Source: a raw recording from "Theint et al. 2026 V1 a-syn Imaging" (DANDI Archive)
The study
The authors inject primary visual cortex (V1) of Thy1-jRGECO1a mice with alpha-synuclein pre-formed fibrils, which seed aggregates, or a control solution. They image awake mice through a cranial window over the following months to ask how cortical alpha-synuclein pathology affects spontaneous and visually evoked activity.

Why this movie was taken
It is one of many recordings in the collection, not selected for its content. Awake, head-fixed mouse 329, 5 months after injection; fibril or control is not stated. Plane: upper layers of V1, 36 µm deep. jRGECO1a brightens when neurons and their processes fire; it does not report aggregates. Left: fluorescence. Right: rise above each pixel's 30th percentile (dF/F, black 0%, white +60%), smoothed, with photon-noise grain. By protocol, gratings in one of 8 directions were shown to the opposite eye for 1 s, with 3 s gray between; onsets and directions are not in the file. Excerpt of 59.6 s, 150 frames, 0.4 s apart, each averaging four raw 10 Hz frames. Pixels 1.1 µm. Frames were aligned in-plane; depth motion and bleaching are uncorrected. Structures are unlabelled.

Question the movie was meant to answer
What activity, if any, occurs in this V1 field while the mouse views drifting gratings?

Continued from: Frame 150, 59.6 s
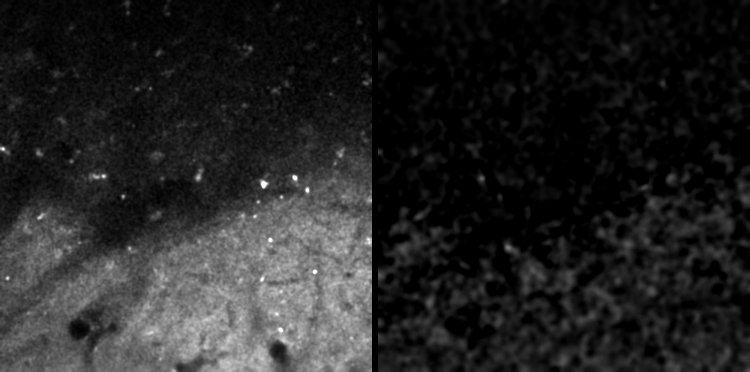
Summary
The field is probably the top of layer 1, cut obliquely, beside dim pia and meninges. Its neuropil would hold apical tufts of deeper pyramidal cells and the axons contacting them. When these fire, calcium enters and jRGECO1a brightens. No neuronal cell bodies stand out, and no single process clearly fires.

Instead, the neuropil repeatedly rises as a sheet, by roughly 5 to 15%, for about one to two seconds. Some rises recur with the gratings. The dim tissue flashes briefly at 3.2 s and then every 4.0 s, 15 times in all, to 59.2 s. The flash adds a similar small amount of light far from the neuropil and even inside vessel-like holes, so it is probably stray light from the screen. The neuropil rises with it and outlasts it by 0.4 to 0.8 s. Other rises, clearest at 9.6, 22.0 and 32.8 s, fall between gratings.

The tissue also drifts slowly in depth, mostly between 20 and 40 s. The neuropil edge retreats by about 8 µm and the border dims by about a quarter. Fast rises occur without measurable change in the capillary-like branches, so movement explains little of them, although it probably adds to the border patch near 26 s.

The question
The movie shows probable visually evoked activity. After allowing for screen light, the neuropil is on average about 5% above its pre-grating level at the flash and 0.4 s later, and near that level by 1.2 s. It is raised 0.4 s after all 15 flashes, by 1 to 10%. Other V1 work also finds reliable neuropil responses to gratings (PMC5519560). The 4 s cycle accounts for only about a third of the neuropil's fast fluctuation; spontaneous or arousal-linked activity probably supplies much of the rest.

A second mouse viewing gratings shows a similar 4 s flash in its dimmest tissue, and three recordings without gratings show none. Logged onsets are missing, so the flash is inferred to mark the gratings, and which part of the 1 s stimulus it marks is unknown. Directions are also missing, so tuning cannot be judged. One animal of unstated treatment says nothing about synuclein effects.

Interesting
1. The neuropil responds as a sheet, without distinct active processes, and its response varies about tenfold between gratings. Visual drive to many tufts, feedback axons, or dense processes blurring together could each give this. I am confident of the timing, less of which processes carry it. Stimulus logs, running and pupil records, and sparse labelling would test it.

2. Rises between gratings are as large as those with them, and the rise peaking at 43.2 s began before the flash. Arousal, or anticipation of a regular stimulus, could contribute. Confidence in anticipation is low. Randomised intervals and behavioural records would separate these.

3. Compact bright bodies persist in the neuropil and along the border through calcium peaks and troughs. They could be autofluorescent perivascular or meningeal cells, or indicator in lysosomes, as reported in Thy1-jRGECO1a mice (PMC6181368). I am confident they persist, but their identity is a guess, and nothing here shows they are synuclein. Spectral imaging and histology with macrophage, lysosomal and phospho-synuclein markers would separate these.

